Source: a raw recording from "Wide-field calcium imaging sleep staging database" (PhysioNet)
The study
The collection holds GCaMP recordings of 12 mice at 16.81 Hz, in 10 s epochs scored by the authors as wake, NREM, REM or artefact; its name indicates sleep staging as the purpose.

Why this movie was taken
It is one recording of many, not picked for what it shows; this minute was chosen to hold a change of state if there was one. It shows live widefield imaging of the whole dorsal cortex, front apparently up. GCaMP reports calcium; single cells are not resolved. Authors' scores: awake 0-20 s, NREM sleep 20-30 s, awake 30-60 s. No stimulus or treatment is stated. Mid-grey is baseline, white +1.6%, black -1.6%; outside the brain is black. One contrast serves the whole movie. The data are as the authors processed them; the whole-brain mean appears to have been removed, so shared slow waves are hidden and regions can look opposed. There are 504 frames over 0-60 s (about 0.12 s apart), each the mean of 2, enlarged 4-fold. Scale not recorded.

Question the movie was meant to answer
Does the spatial pattern of cortical calcium signal differ between epochs scored as awake and as NREM sleep, and if so where and when?

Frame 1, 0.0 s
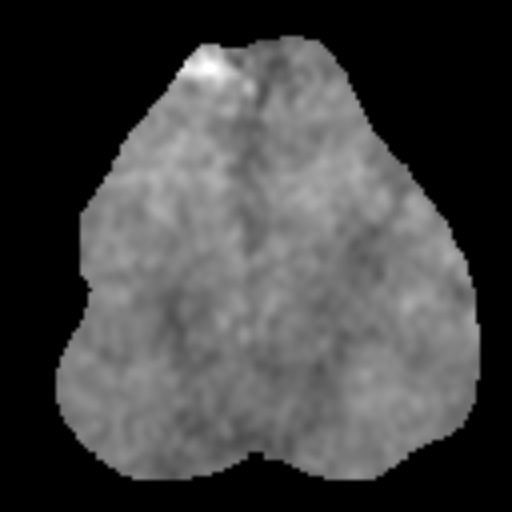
The dorsal cortex of the mouse is a paired sheet of connected areas: frontal and motor cortex anteriorly, somatosensory cortex laterally, retrosplenial cortex along the posterior midline and visual cortex behind. When neurons fire, calcium enters through voltage-gated channels and GCaMP brightens, so each patch here sums many cell bodies and much neuropil. Callosal fibres and shared thalamic input usually make matching areas of the two hemispheres rise together. In waking, acetylcholine and noradrenaline keep cortical neurons depolarised and let areas act fairly independently; in NREM sleep, that drive falls and neurons alternate between firing and silence in slow waves that sweep across the cortex. The recording asks whether this shift changes the regional pattern, although removing the whole-brain mean hides whatever all areas share.

The mouse is scored awake, and its cortex shows only weak regional differences. Motor and somatosensory territories sit slightly above the medial posterior cortex, including probable retrosplenial areas, roughly alike in both hemispheres, which fits modest coordinated activity. The exception is a strong focus at the frontal pole of one hemisphere. It could be local frontal activity, but having no partner across the midline and lying at the edge, it may equally reflect blood flow or movement.

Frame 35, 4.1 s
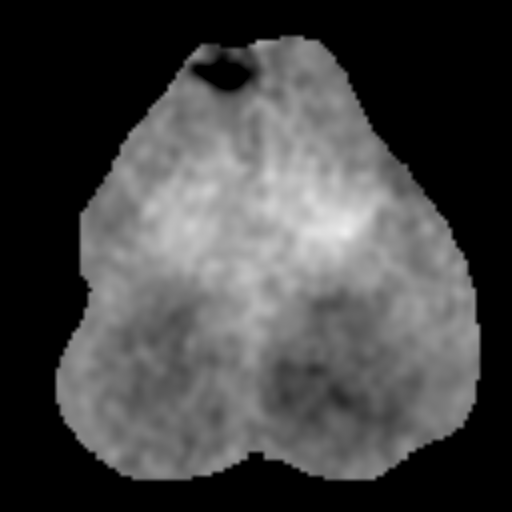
The awake cortex shifts quickly between frontal and sensorimotor activation. Both frontal motor areas rise together within 0.4 s while limb and parietal cortex falls, and they are back at baseline by 0.6 s. The medial sensorimotor cortex of one hemisphere, probably limb territory, takes over at 0.7 s and peaks near 1.3 s, when its counterpart follows more weakly; both have largely faded by 2.0 s. From 3.3 s activity builds again, and by 4.1 s both hemispheres' motor and somatosensory areas are high, now strongest on the opposite side, while visual and neighbouring parietal cortex is low. A movement followed by its sensory feedback would explain motor cortex leading limb cortex, with callosal fibres sharing the signal, but spontaneous activity would look similar and no behaviour is recorded here. The posterior dip may be partly relative, since removing the mean pushes quiet areas down when others rise.

The frontal-pole focus gives way to an adjoining, enlarging deficit that lasts through the lull and the second rise and stays one-sided. That weakens the local-activity reading and favours a blood vessel or movement.

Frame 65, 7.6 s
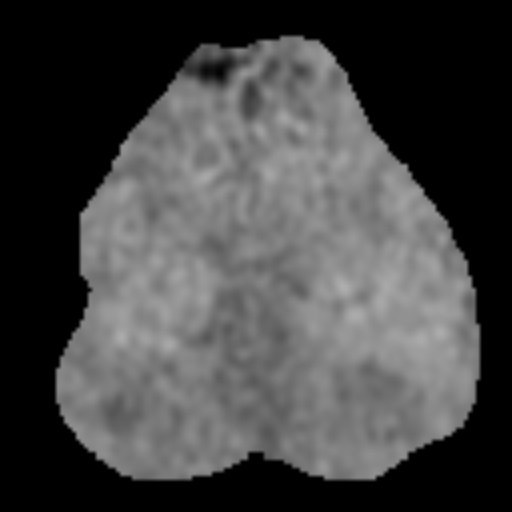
The awake cortex sustains its second sensorimotor burst for about 3 s, and activity shifts between areas before it ends. By 4.7 s it has spread forward through both motor cortices. At 5.8 s the strongest activity lies in medial sensorimotor cortex, probably hindlimb or trunk territory, and has switched to the opposite hemisphere. That part fades by 7.0 s, but both frontal motor areas, near baseline at 6.1 s, are active again by 6.9 s and quieten only by 7.6 s. Such shifting suits an extended movement engaging different body parts, though this remains a guess. Visual cortex recovers as the burst ends, which fits its dip being partly relative. At 7.6 s probable retrosplenial cortex is slightly low.

Thin branching dips along the midline and toward it, clearest at 5.8-7.0 s, are probably veins joining the sagittal sinus. They darken together in both hemispheres, so a shared cause is likely: blood volume, which usually rises a second or so after firing and absorbs light, or a raised whole-brain signal whose removal makes vessels without GCaMP look low. Brain movement could contribute.

The frontal deficit shrinks only as the burst ends, by 7.6 s.

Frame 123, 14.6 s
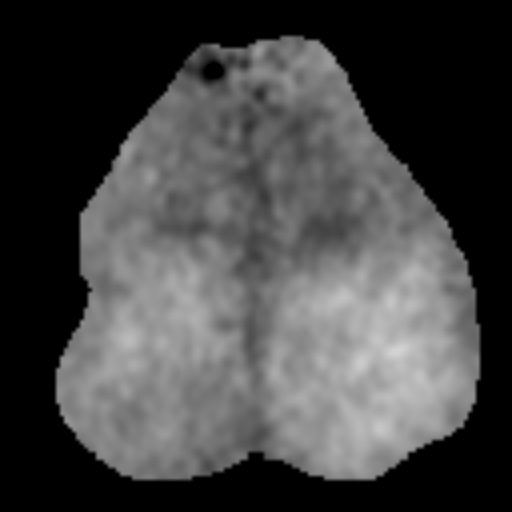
The awake cortex shifts its activity from front to back over about 3.5 s, mostly in both hemispheres together. After a weak midline rise at 8.8 s, probably retrosplenial, frontal and lateral motor cortex is briefly active on both sides at 9.3 s. Both frontal motor areas rise again and are strongly active by 11.1 s while medial parietal and retrosplenial cortex is low. By 12.3 s activity has moved to somatosensory cortex on both sides, peaking near 13.0 s, as motor cortex falls unevenly. It lies further lateral at 13.4 s and reaches parietal and visual cortex by 14.6 s, most strongly in one hemisphere.

Corticocortical connections could carry such a sequence, as in the slow travelling patterns described in quiet wakefulness, but separate bursts or a movement followed by sensory feedback also fit; the earlier frontal burst at 9.3 s had no such sequel, which favours separate events. NREM slow waves usually cross the cortex in well under a second, so this does not by itself indicate sleep. Mean removal probably exaggerates the front-back opposition.

The midline band at 14.6 s, probably the sagittal sinus, fits residual blood signal. The frontal-pole deficit lapses at about 9.6-10.4 s and then returns, following neither the motor activation nor its fall, again favouring an artefact.

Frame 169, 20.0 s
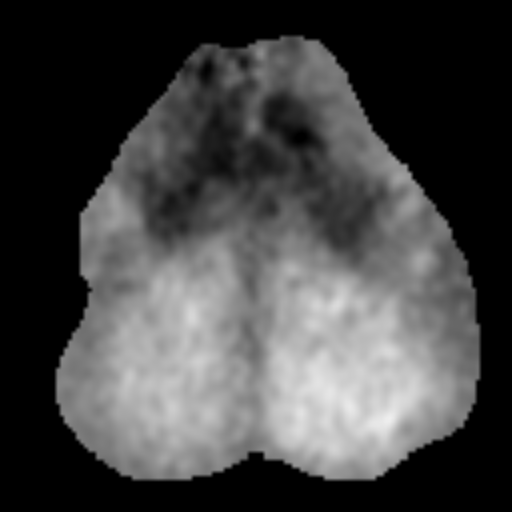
The cortex keeps and sharpens its posterior bias while still scored awake. Parietal and visual cortex stays relatively active, more so in one hemisphere. A front-back split peaks at 16.3 s; both frontal motor areas then recover by 17.6 s, while medial sensorimotor cortex, probably limb territory, reaches its lowest point so far on both sides at 17.7 s. From 19.2 s the low zone moves forward: both frontal motor areas drop steeply within 0.4 s as parietal and visual cortex rises in both hemispheres. This sharpest split holds from about 19.5 to 20.0 s, while medial sensorimotor cortex climbs back to baseline.

A synchronous frontal silent period, as in an NREM slow wave, would fit this speed, symmetry and half-second hold; waning arousal could favour it, and slow waves also occur in resting wakefulness (PMC5401891). Motor quiet in a still, awake animal also fits, and mean removal may exaggerate the posterior rise. The split is complete before the score changes, and the bias has already lasted several seconds, so neither the 10 s scoring nor one frame can date sleep onset.

The frontal-pole deficit waxes and wanes without following the split; vessel or movement artefact remains likely.

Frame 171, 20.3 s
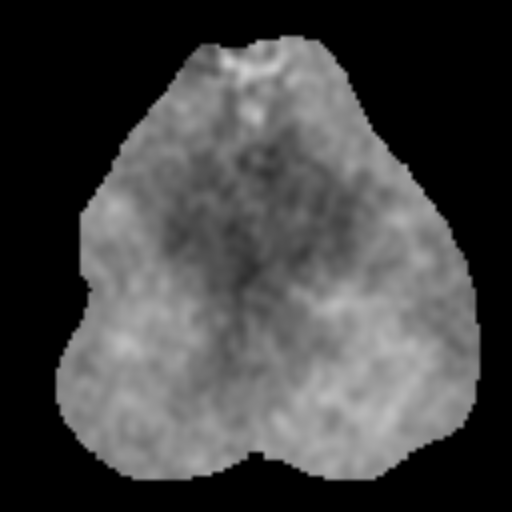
The cortex loses its sharp front-back split almost at once as scored NREM begins. By 20.2 s both frontal motor areas have recovered about two thirds of their deficit and parietal and visual cortex has fallen back toward baseline. By 20.3 s a milder low zone lies farther back, in medial sensorimotor cortex on both sides and along the midline into probable anterior retrosplenial cortex.

Frontal neurons resuming firing after a silence of about half a second could produce this, and the backward shift would suit a slow wave travelling from front to back, as described in NREM sleep. However, most of the change takes about 0.1 s, the largest step in the recording, and the posterior fall is quick for GCaMP, whose signal usually decays more slowly, so a brief artefact or the removal of a shared change may contribute. The step coincides with the 10 s scoring boundary, but the split had already held for half a second in the previous epoch and the boundary at 10 s brought no such step, so a processing edge is an unlikely cause of the split itself.

The frontal pole brightens in irregular midline patches, more suggestive of vessel or movement artefact than local firing.

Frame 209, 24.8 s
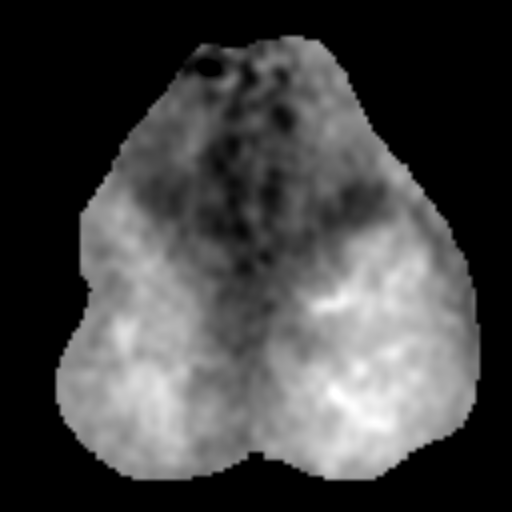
The cortex, now scored NREM, settles into a lasting regional split that then deepens abruptly. From 21.0 to 24.1 s medial sensorimotor cortex stays low, with the dip narrowing and widening along the midline, while parietal and visual cortex stays higher, more so in one hemisphere. By 22.5 s paired low wings reach laterally, probably into forelimb or face territory. Between 24.1 and 24.8 s these wings and medial motor cortex fall steeply as posterior cortex rises.

The paired wings favour a neural contribution: sensorimotor neurons falling silent together, as in a large NREM slow wave, would fit, though motor quiet would too. In other mice NREM activity alternates between a pattern with low sensorimotor and high occipital cortex and its opposite (PMC9653484), and this resembles the first. A split nearly as strong appeared in scored wake at 19.5-20.0 s, so the pattern is not specific to sleep.

The patchy midline dips and a fixed bright parietal streak in one hemisphere probably reflect vessels. Blood volume rises in NREM (PMC7758068) and may add to the dimming, although more blood alone should darken the streak, not brighten it.

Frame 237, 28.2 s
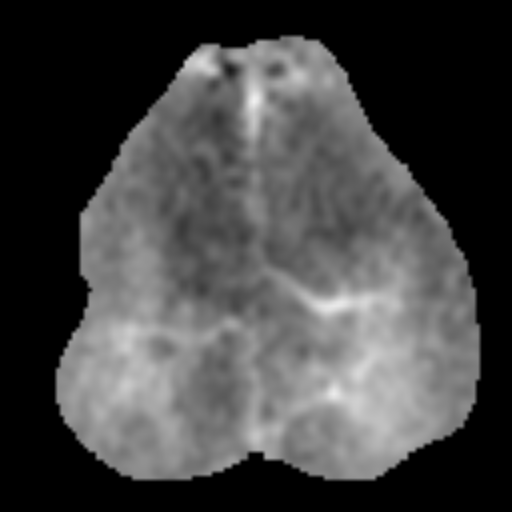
The sensorimotor cortex, scored NREM, reaches its lowest level so far, stays there for about 3 s and then recovers. The lateral wings dominate at 25.4 s. By 25.9 s they join across medial sensorimotor cortex into a paired low territory, which stays deep until 27.1 s, with the strongest front-back split at 26.4 s. It is weaker by 27.6 s and mild by 28.2 s, as the parietal and visual excess also fades. A single slow-wave silence usually lasts a few hundred milliseconds, so the large-slow-wave reading at 24.8 s now looks too simple. Several waves, or a slower drop in sensorimotor firing, fit better; motor quiet and blood-volume change remain possible.

The anterior sinus begins to stand out from the tissue beside it by 25.9 s, and the veins crossing the cortex, including the parietal streak, brighten in both hemispheres to a shared peak near 26.7 s, confirming the streak's likely vascular origin. Less absorbing blood could brighten them, but NREM usually brings more (PMC7758068). Vessels lack GCaMP, so removing a falling whole-brain mean would also make them look high, hinting at a shared cortical decline hidden from view.

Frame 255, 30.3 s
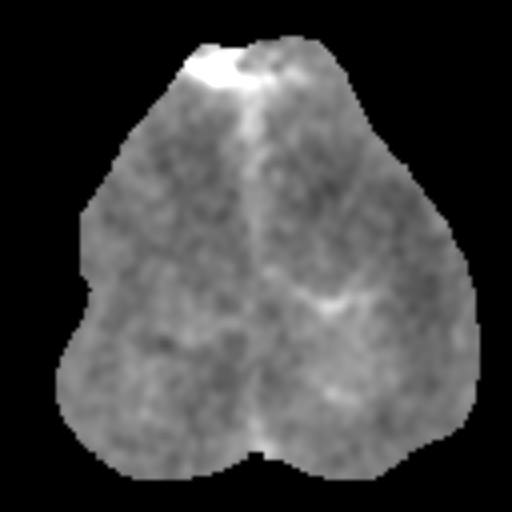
The cortex lets its NREM split fade as the score returns to awake, but not in one step. Sensorimotor and posterior areas have moved closer to baseline by 28.9 s. At 29.2 s lateral somatosensory and neighbouring parietal cortex rises briefly, more strongly in one hemisphere, while a narrow medial zone stays low. Paired medial motor areas dip again by 29.9 s, then nearly flatten by 30.3 s.

Returning acetylcholine and noradrenaline would weaken shared silences and could leave such a flat pattern. A lull between slow waves would look similar. The fading starts over two seconds before the score changes and the boundary itself brings no abrupt step, so the 10 s score lags or averages over what the cortex is doing.

The frontal-pole signal swells from 28.5 s, reaches across the midline and merges with the sinus, which brightens along its length by 29.9 s. That continuity favours blood flow or movement, perhaps as the animal rouses, though no behaviour is recorded.

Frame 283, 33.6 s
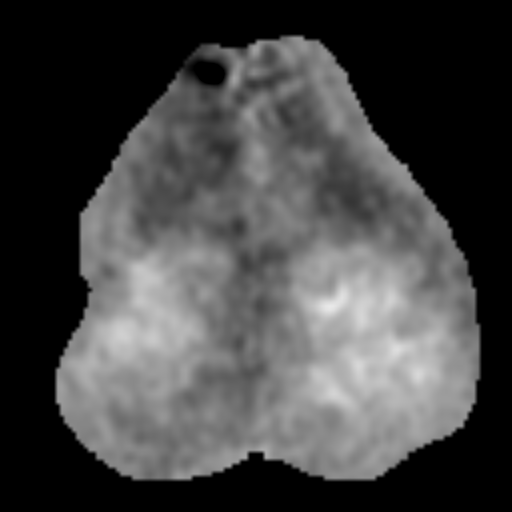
The cortex, scored awake again, leaves its flat state and rebuilds a front-back split. Anterolateral areas rise slightly at 30.9 s while paired medial sensorimotor zones dip. By 31.4 s activity has moved into medial sensorimotor and parietal cortex of both hemispheres. From 32.6 s it shifts backward and outward, and by 33.6 s parietal cortex and neighbouring somatosensory and visual areas are high while frontal motor and probable retrosplenial cortex are low.

Corticocortical spread, as in the earlier scored-wake sequence, could explain this; building over more than a second, it is too slow for one typical slow wave. Quiet wakefulness or lingering drowsiness fits. The 30.3 s flatness now looks more like a lull than a stable waking pattern, and a posterior bias again does not distinguish sleep.

The sinus and its branches fade during the sensorimotor rise and the frontal pole reverses from high to low near 32.8 s, suggesting changing blood flow or movement. The parietal vein is bright again by 33.6 s as the split returns, while the sinus is not. A hidden whole-brain signal that recovers and then falls could explain the veins but not this difference from the sinus.

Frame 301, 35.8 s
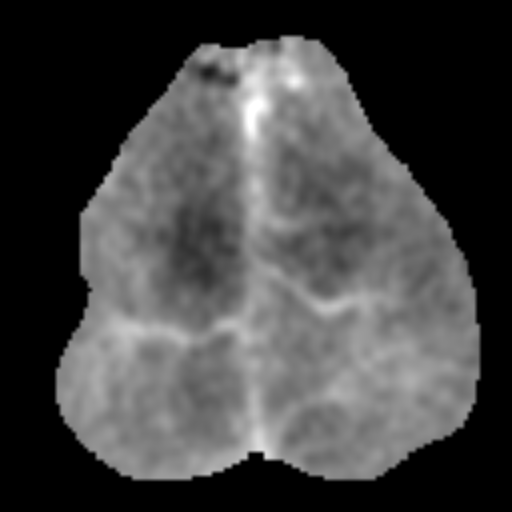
The cortex, still scored awake, lets its posterior activity subside while the paired low territory moves back from frontal motor into medial sensorimotor areas. The split stays strong until about 34.7 s, when one hemisphere's low zone has deepened and reached probable limb territory and its partner remains low farther forward and laterally. By 35.8 s parietal and visual cortex is near baseline and both low zones are medial, the first still deeper.

A backward-spreading fall in firing, or frontal recovery while sensorimotor neurons stay quiet, would fit. Taking over a second, it is slow for one typical slow wave. Similar fading with emerging vessels occurred in scored NREM, so lingering drowsiness is plausible, but the pattern does not identify sleep.

The sinus fade noted at 33.6 s was brief: it brightens from the front by 34.0 s and along its length by 34.7 s, with cross-cortical veins distinct in both hemispheres by 35.8 s. Such shared brightening suits a blood-signal change or a falling hidden whole-brain signal better than local firing.

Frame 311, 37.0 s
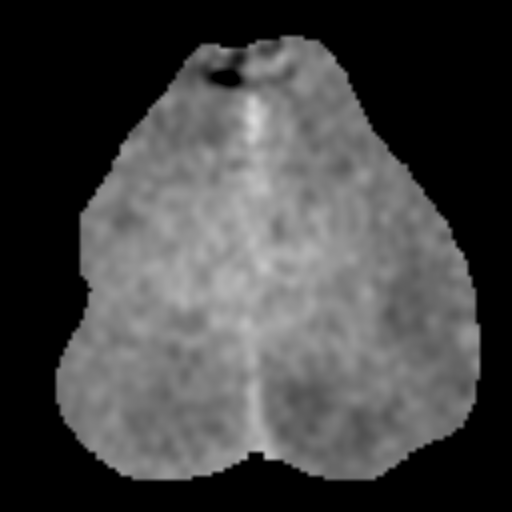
The sensorimotor cortex, scored awake, leaves its low state and ends slightly active in both hemispheres. The paired medial dips weaken by 36.1 s. At 36.4 s anterolateral areas, probably lateral motor and face or forelimb somatosensory cortex, rise briefly on both sides. At 36.7 s limb territory is still low, but the bright midline has widened beyond the sinus, suggesting that medial cortex has joined in. Within the next 0.3 s medial sensorimotor cortex turns modestly high on both sides, while visual and lateral somatosensory cortex dips, mainly in one hemisphere.

The order, anterolateral first and medial next, resembles that at 30.9-31.4 s, so a repeated corticocortical spread is plausible. Sensorimotor neurons resuming firing, through brief arousal or movement, would also fit, as would an active phase of lingering drowsiness.

The cross-cortical veins vanish as the tissue recovers. A rising hidden whole-brain signal would explain this, supporting the mean-removal reading, although blood-signal change remains possible.

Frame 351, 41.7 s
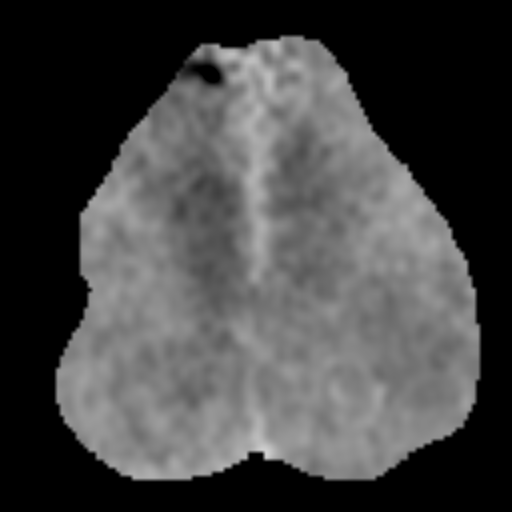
The cortex, scored awake, passes from bilateral motor activity through one local lateral burst to a paired low state. Both frontal and lateral motor areas, with some medial sensorimotor cortex, rise sharply in both hemispheres at 37.8 s and fade by 38.5 s. Between 39.0 and 39.3 s a compact patch of lateral cortex, probably whisker, secondary somatosensory or auditory territory, becomes active in one hemisphere while limb territory beside it dips. By 39.6 s the patch is half as strong, forelimb and limb cortex of the other hemisphere is moderately active, and both frontal motor areas are low. Medial sensorimotor cortex then falls on both sides from 40.0 s.

A brief whisker contact, sound or spontaneous burst could drive the patch, and its rounded shape argues against a vein. Its exact partner would lie at or beyond the edge of the imaged cortex, so it could be missed; the response 0.2-0.3 s later across the midline suggests callosal spread or a bilateral stimulus.

The paired dip weakens by 40.9 s, then deepens and extends forward through medial motor cortex by 41.7 s, as the sinus between stands out sharply. Motor quiet or lingering drowsiness would fit; resembling the NREM-scored dips, it again shows that this pattern does not identify sleep.

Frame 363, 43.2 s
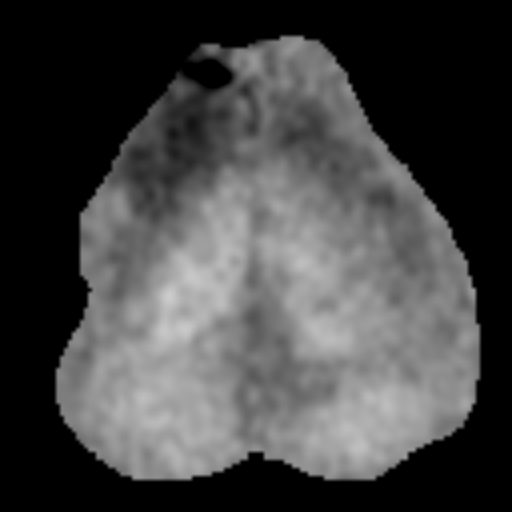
The cortex, scored awake, switches abruptly from a paired sensorimotor low state to strong activation of medial sensorimotor cortex. The medial motor dips weaken by 42.5 s, and by 42.7 s the low zones lie farther back, in probable limb territory on one side and lateral somatosensory-parietal cortex on the other. Within the next 0.2 s, medial sensorimotor cortex becomes active in both hemispheres. By 43.2 s activity has spread backward into parietal and visual cortex, while frontal motor cortex is deeply low, more so in one hemisphere, and probable retrosplenial cortex is low.

A synchronous return to firing, as at the start of a slow-wave active phase, would fit this speed and symmetry; so would a brief arousal or movement. The sinus loses its contrast as the tissue brightens, suggesting a hidden whole-brain rise. Frontal cortex may therefore simply not have joined in, since its apparent fall is fast for GCaMP decay. Coming mid-epoch, the switch shows that the cortex itself can reorganise within a fifth of a second.

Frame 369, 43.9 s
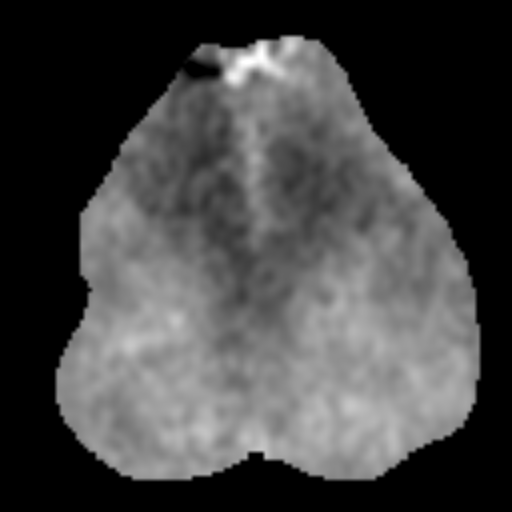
The sensorimotor cortex, scored awake, first concentrates its burst and then interrupts it abruptly. By 43.4 s visual cortex has fallen toward baseline while activity gathers into two matching patches, probably limb and trunk somatosensory cortex. That symmetry fits callosal or shared thalamic drive. The patches weaken slightly by 43.8 s as medial motor cortex sinks. Within the next 0.1 s they drop to half or less, and the frontal low zone widens toward the midline and back through medial sensorimotor cortex, leaving a broad, milder parietal and visual excess.

The burst has lasted about a second. Neurons falling silent together at the end of a slow-wave active phase would suit this drop, and so would a brief arousal or movement ending, but one step is too little to tell an end from a pause. It is also fast for GCaMP decay, so part may be relative.

The sinus emerges from the front as the tissue dims, consistent with a hidden whole-brain fall or a blood-signal change. Frontal cortex stays low as the burst drops, so the suggestion at 43.2 s that it merely failed to join in now looks incomplete.

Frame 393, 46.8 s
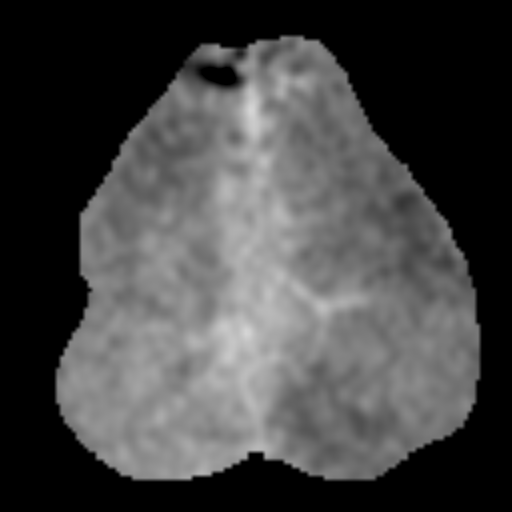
The sensorimotor cortex, scored awake, rebuilds its burst more strongly than before, then passes through a backward-moving low phase to near-flat. The paired limb-trunk and parietal patches return within 0.1 s of their sudden drop, peak near 44.1 s and are still strong at 44.4 s, while both frontal motor areas sink deeply. By 44.9 s the deepest low has moved into medial sensorimotor cortex. At 45.3 s it reaches probable retrosplenial cortex as frontal motor cortex recovers, unevenly. The low then weakens, and by 46.8 s the medial cortex is slightly high, while lateral somatosensory and visual cortex dips in one hemisphere.

Neurons falling silent and recovering from front to back could produce this, but the shift is slow for one typical slow wave. Delayed blood-volume rise over the recently active medial cortex could also darken it.

The cross-cortical veins brighten as the burst fades, then dim as the tissue recovers, again consistent with a hidden whole-brain fall and recovery. The frontal pole's reversal remains more like vessel or movement artefact.

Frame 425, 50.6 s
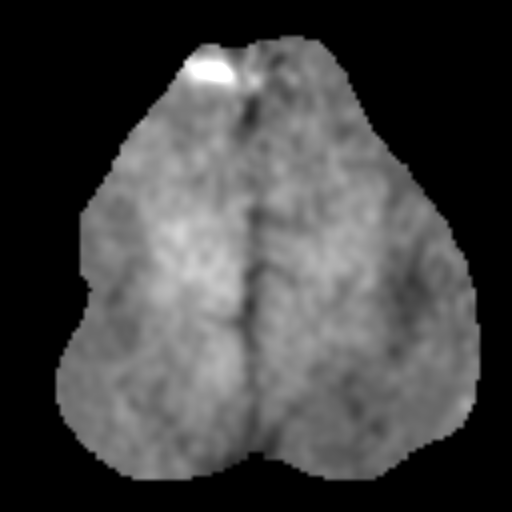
The sensorimotor cortex, scored awake, leaves its near-flat state and builds a new medial burst in both hemispheres. A medial excess widens by 48.7 s, and by 49.3 s lateral somatosensory and neighbouring parietal cortex is low on both sides, more deeply in one hemisphere. By 50.0 s medial sensorimotor and parietal cortex, probably limb and trunk territory, is distinctly active, more so in the other hemisphere, where the activity extends back into probable retrosplenial cortex. By 50.6 s activity extends forward into motor cortex, while the lateral lows weaken only slightly.

Shared thalamic or callosal drive during movement or arousal would fit, as would an active phase of drowsiness. Forward spread argues against a fixed front-to-back sequence. The 50 s epoch boundary passes without a step, so the burst is not a product of how the epochs were processed.

The sinus turns dark as the tissue brightens, which fits a hidden whole-brain rise or more absorbing blood. However, the veins crossing the cortex were already dark in both hemispheres at 49.3 s while the sinus was still bright, and they had faded by 50.0 s, so mean removal alone, favoured earlier, cannot explain every vessel change.

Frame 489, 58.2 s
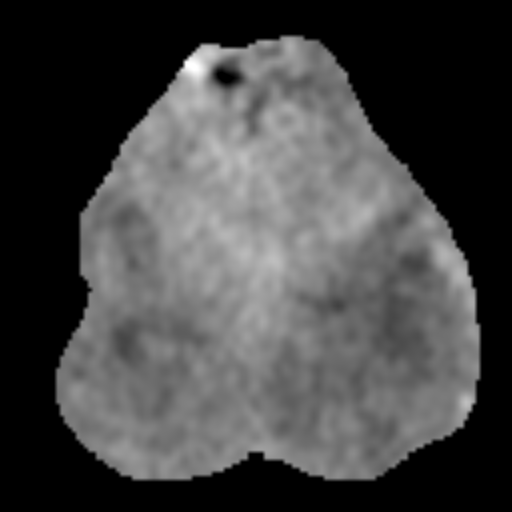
The sensorimotor cortex, scored awake, lets one burst fade and builds another, while lateral somatosensory and visual cortex of one hemisphere stays low until about 55 s. By 51.9 s the paired activity has moved forward and outward, probably into forelimb territory. It is milder and farther back at 53.1 s and almost gone by 54.4 s. By 55.7 s frontal motor and forelimb cortex is higher again as parietal cortex falls and the one-sided lateral low eases; medial sensorimotor cortex joins at 56.1 s. Matching forelimb patches peak near 56.9 s, then weaken into a broad medial excess by 58.2 s.

This front-high pattern reverses the scored-NREM split and resembles the early waking bursts, so renewed arousal or movement fits. Scored wake has shown both patterns, however, so neither is a reliable marker of state. The one-sided lateral low lasts several seconds, too long for a slow-wave silence; weaker sensory input or a local blood-volume change would fit better.

The cross-cortical veins darken by 55.8 s and the sinus by 56.5 s, both before the forelimb peak, consistent with a hidden whole-brain rise or more absorbing blood. At the frontal pole, a bright edge beside a dark spot that comes and goes suggests a shifting vessel or tissue boundary, supporting movement.

